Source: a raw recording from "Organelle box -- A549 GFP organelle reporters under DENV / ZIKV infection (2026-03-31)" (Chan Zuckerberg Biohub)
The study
Live A549 human lung adenocarcinoma cells, each well carrying one GFP-tagged organelle marker, were imaged in 3D every 6 h on a spinning-disk confocal in two uninfected wells, a Dengue virus well and a Zika virus well. The collection pairs organelle reporters with label-free phase across these conditions.

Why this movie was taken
It is one of 9 fields from the Zika virus well (D6) with this marker, not chosen for what it shows. Left panel: GFP-tagged RAB11A, a marker for recycling endosomes, as a maximum projection that may not span the full cell depth (gamma 0.7; the brightest parts can saturate). Right panel: label-free phase of the same field, one plane. Scale 0.352 µm per pixel. Only 4 frames, at 0, 6, 12 and 18 h after the first frame; filming began a few hours after virus was added, exact delay and dose not given. No channel reports which cells are infected. Cells can move, divide or detach unseen between frames. Bleaching, drift and focus are uncorrected. Fields of one well may overlap and are not independent replicates.

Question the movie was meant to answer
Do the distribution and brightness of the RAB11A signal, and the shape and number of the cells, change over 18 h in a Zika-exposed well, and how would this compare with uninfected wells?

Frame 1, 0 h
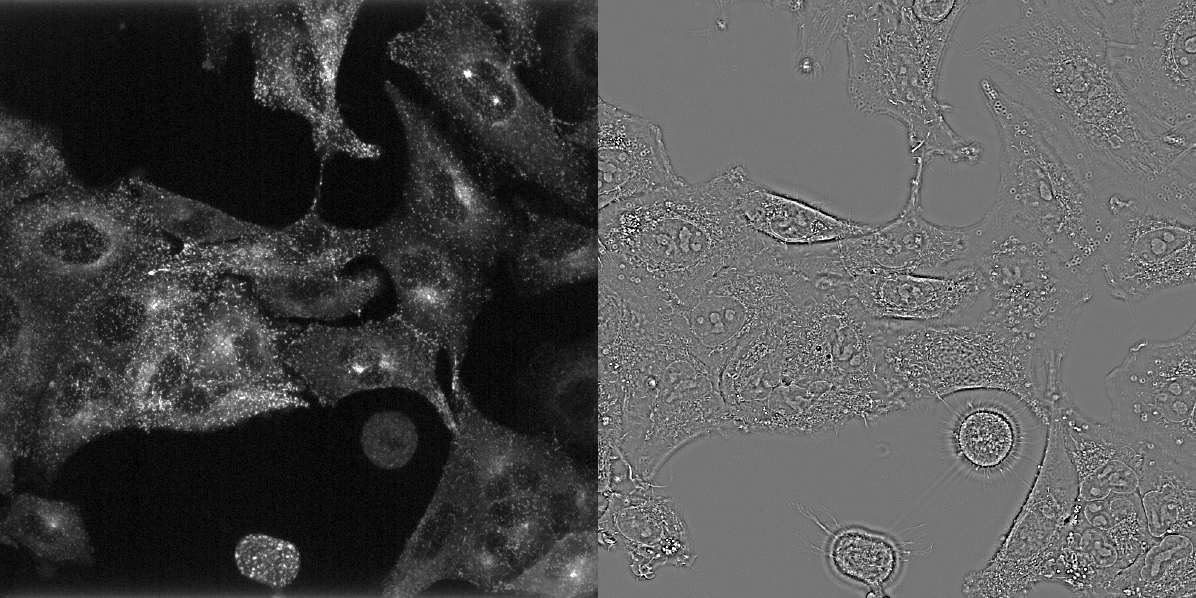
A549 cells continually take up plasma membrane and receptors, and return part of this cargo through recycling endosomes. RAB11A switches between a GDP-bound form, largely held soluble in the cytosol, and a GTP-bound form on membranes. There it recruits effectors that link vesicles to motors and to the exocyst. In many cells these carriers gather around the centrosome and travel outward along microtubules, finishing on cortical actin. Zika virus replicates on remodelled ER and leaves through the secretory pathway, and RAB11 has been implicated in flavivirus release in other work, so the movie asks whether infection rearranges this compartment or kills cells.

At this early stage the recycling system looks largely intact. Several cells hold a compact RAB11A cluster beside the nucleus, probably pericentrosomal, with scattered puncta reaching the periphery. Puncta crowd one protrusion's tip and line the thin strand joining two cells, consistent with outward delivery. Two cells have paired juxtanuclear foci, possibly separated centrosomes. Signal differs widely between neighbours, which may reflect reporter expression as much as physiology.

Most cells are flat and spread, with clear nucleoli, in a patchy monolayer. Two are rounded and still tethered by fine retraction fibres; they could be mitotic, poorly attached or dying. Nothing here identifies infected cells.

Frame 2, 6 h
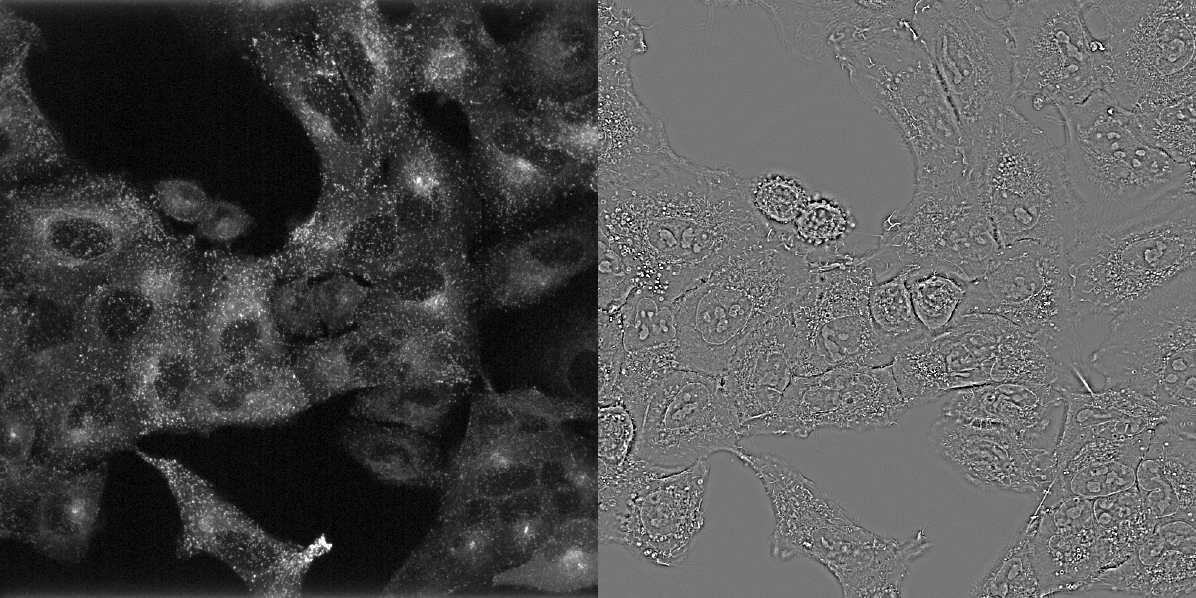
The monolayer is still proliferating and spreading, with no obvious cell loss. The smooth rounded cell has gone, and two similar-sized cells lie flattened side by side near its place, probably its daughters after mitosis. The strongly labelled rounded cell has probably respread into the elongated cell nearby. Dying therefore now looks the least likely of the three explanations for those two cells. Two further pairs look like recent divisions: one still rounded at the free edge, the other wedged where a single puncta-poor cell lay.

The paired foci have also gone, in a way that fits separated centrosomes. Where one of those cells lay above the lower gap, two nuclei now sit close together with a diffuse RAB11A cluster on the outer side of each, so that cell has probably divided too. The other cell's place is occupied by two cells with one cluster each, but crowding there makes its descent less certain. All these divisions fell between frames.

Cells also close the small gap once bridged by the thin strand, probably through protrusion and crowding. RAB11A puncta crowd the elongated cell's tip and a corner of the free edge, consistent with recycled membrane reaching active margins, though thin, folded edges could also concentrate signal. Single juxtanuclear clusters persist in several cells. No virus-specific rearrangement is evident.

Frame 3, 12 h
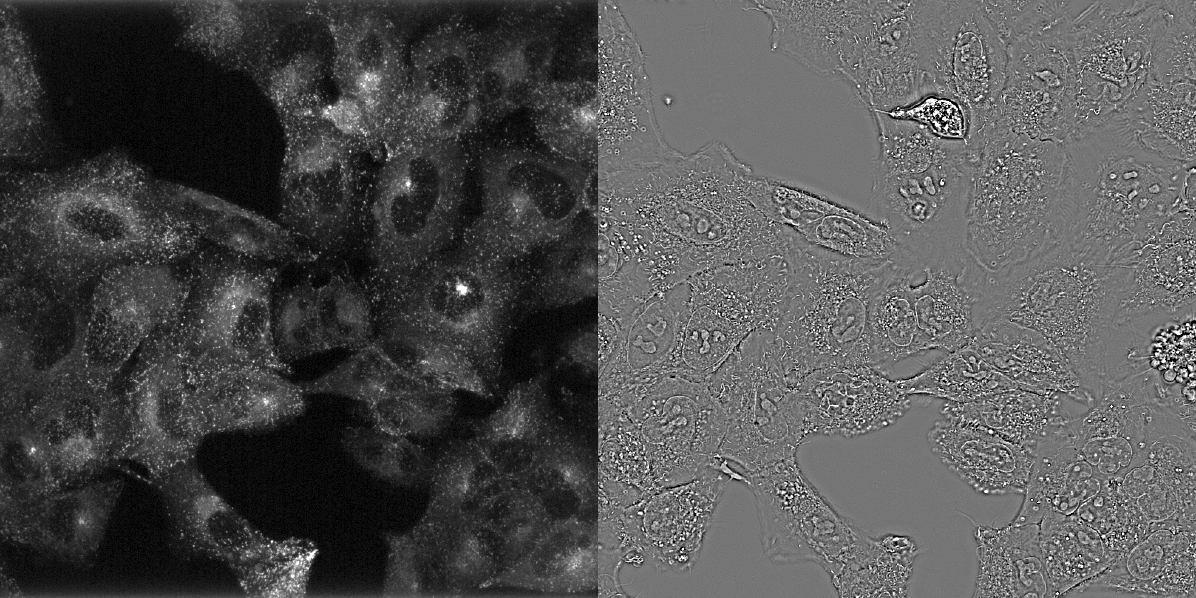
Division is still being followed by normal respreading, but the first plausible signs of cell stress now appear. The rounded pair at the free edge has flattened into an elongated pair along that margin, and the wedged pair has spread into two side-by-side cells with distinct nuclei, supporting recent mitosis for both. The two close nuclei above the lower gap now belong to two separate elongated cells, which supports division of the cell that had paired foci.

Compact RAB11A foci stand out in two cells, probably as pericentrosomal clusters. In one, a juxtanuclear cluster has tightened into an intense focus over the nucleus, with more than twice its earlier local contrast. In the other, the focus is about as strong as at 6 h but now sits in the notch of an indented nucleus. Foci nearly as strong were present at 0 h, so compaction itself is not new and is a poor sign of infection. In Zika-infected A549 cells, replication vesicles do gather at the microtubule-organizing centre, within a microtubule cage (PMC13288479), but nothing here shows such a compartment. Most cells keep dispersed puncta, and the elongated cell's tip still concentrates them.

One cell near the upper free edge has contracted into a refractile, tailed body with strong diffuse RAB11A, perhaps detaching or dying. A blebbed, weakly labelled mass at the far side of the sheet resembles a dead cell, although it could have drifted in or lie outside the projected depth.

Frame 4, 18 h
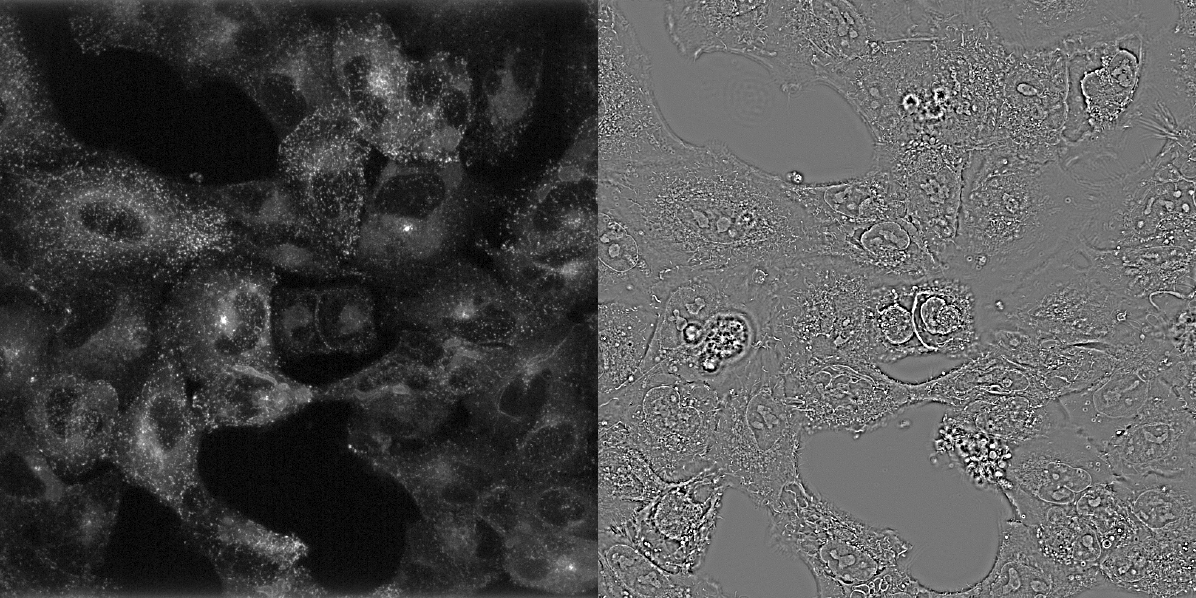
Some cells are now probably dying, while the recycling system in most survivors keeps its layout. The lower of the two presumed daughters of the smooth rounded cell, flat beside the lower gap until now, has been replaced by a blebbed, granular mass with a trailing strand and very little RAB11A signal, so it probably died in place, while its sister remains spread. A similar rounded, blebbed mass over the left side of the sheet lies on or beside a contracted, angular cell and could be another dying cell or drifting debris. The tailed, refractile cell has gone; vesicular debris lies near its place, but it may also have respread.

RAB11A foci are not steadily collapsing. The focus over the nucleus has loosened into a dimmer juxtanuclear cluster, the notched nucleus has lost most of its indentation while its focus keeps its strength, and a cluster in a third cell has tightened into a bright focus. This weakens infection as the explanation and favours ordinary centrosomal variation. Elsewhere, puncta line cell margins, while the elongated cell's tip is weaker.

The wedged pair keeps about the same footprint, but its curved boundary, already faintly marked by RAB11A at 12 h, is now thick and refractile. A second pair near the upper edge has gained a similar lobed, refractile rim as its cytoplasm draws in. Retraction of neighbours from each other, or large vacuoles, could produce this. Zika-induced vacuolation is known in other cell types (PMC9555206), but without an infection marker neither these rims nor the deaths can be assigned to virus.

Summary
RAB11A marks membranes that return internalised receptors and lipids to the cell surface. It normally cycles between a soluble GDP-bound form and a GTP-bound form that recruits motors and tethers. In these A549 cells, the compartment keeps its usual layout throughout, with juxtanuclear clusters, probably pericentrosomal, and scattered peripheral puncta. At 0 h, two rounded cells sit in the gap and two flat cells carry paired foci. By 6 h, one rounded cell has probably divided and the other probably respread; two further pairs look newly divided, and at least one cell with paired foci has probably become two. By 12 h, the new pairs have flattened. Compact foci come and go: strong ones are present at 0 h, one tightens by 12 h and loosens by 18 h, one is steady from 6 to 18 h, and a third tightens by 18 h. Signs of damage come late. A refractile tailed cell and a blebbed mass appear at 12 h. By 18 h a granular mass has replaced one presumed daughter cell beside the lower gap, which probably died in place, and two cell pairs have gained refractile, lobed boundaries.

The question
The movie answers the question partly. RAB11A distribution changes in individual cells, but there is no field-wide collapse or loss of puncta, and compact foci of similar strength occur in three fields from the two uninfected wells. Typical RAB11A brightness over cell-covered areas falls by about 11 to 16% from 0 to 18 h in this field and two others from the Zika well, and rises by about 7 to 25% in those uninfected fields. Simple bleaching would be expected to dim both, so a difference between wells is possible, but cell thickness, projection depth and which cells occupy the field could also produce it. Cell shape differs more clearly. Cells spread from about 74 to 88% of this field, and uninfected cells spread too. However, high-contrast, refractile texture grows from about 17 to 30% of the cell-covered area here and also rises in both other Zika fields (27 to 46% and 34 to 43%), where several cells at 18 h have lobed, refractile rims. It changes little or falls in the uninfected fields (27 to 27%, 15 to 18% and 23 to 17%), which show a few clumped masses but no clear rims of this kind. This fits late damage in the Zika well, although focus can alter such texture. The fields come from only one Zika well, and no channel reports infection, so the virus is a plausible but unproven cause. Net cell number was not counted.

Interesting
1. The elongated cell concentrates RAB11A at the same tip at 6, 12 and 18 h, with a ruffled margin visible there at 6 h and roughly half the local contrast by 18 h. This could be polarised recycling that supports protrusion and then subsides. Confidence is moderate, because a folded edge would also look bright. A membrane dye would correct for thickness, and transferrin pulse-chase with minute-scale imaging would test delivery.

2. The wedged pair stays poor in puncta from 6 to 18 h, like the cell that preceded it, and its shared boundary becomes thick and refractile while its footprint barely changes. Low delivery or low reporter expression may be inherited; the boundary could be retraction between sisters, a large vacuole or, less likely, cell-in-cell invasion. Confidence is low to moderate. Ten-minute tracking, 3D membrane staining, an ER marker and antibody to total RAB11A would separate these.

3. At 12 h, one focus sits in a nuclear notch, and by 18 h the notch has mostly gone while the focus keeps its strength. The centrosome may transiently indent the nucleus, or a viral compartment may press on it, since Zika replication vesicles gather at the microtubule-organizing centre in A549 cells (PMC13288479). Confidence is low. Staining for pericentrin, double-stranded RNA and viral envelope, in infected and uninfected wells, would test both.

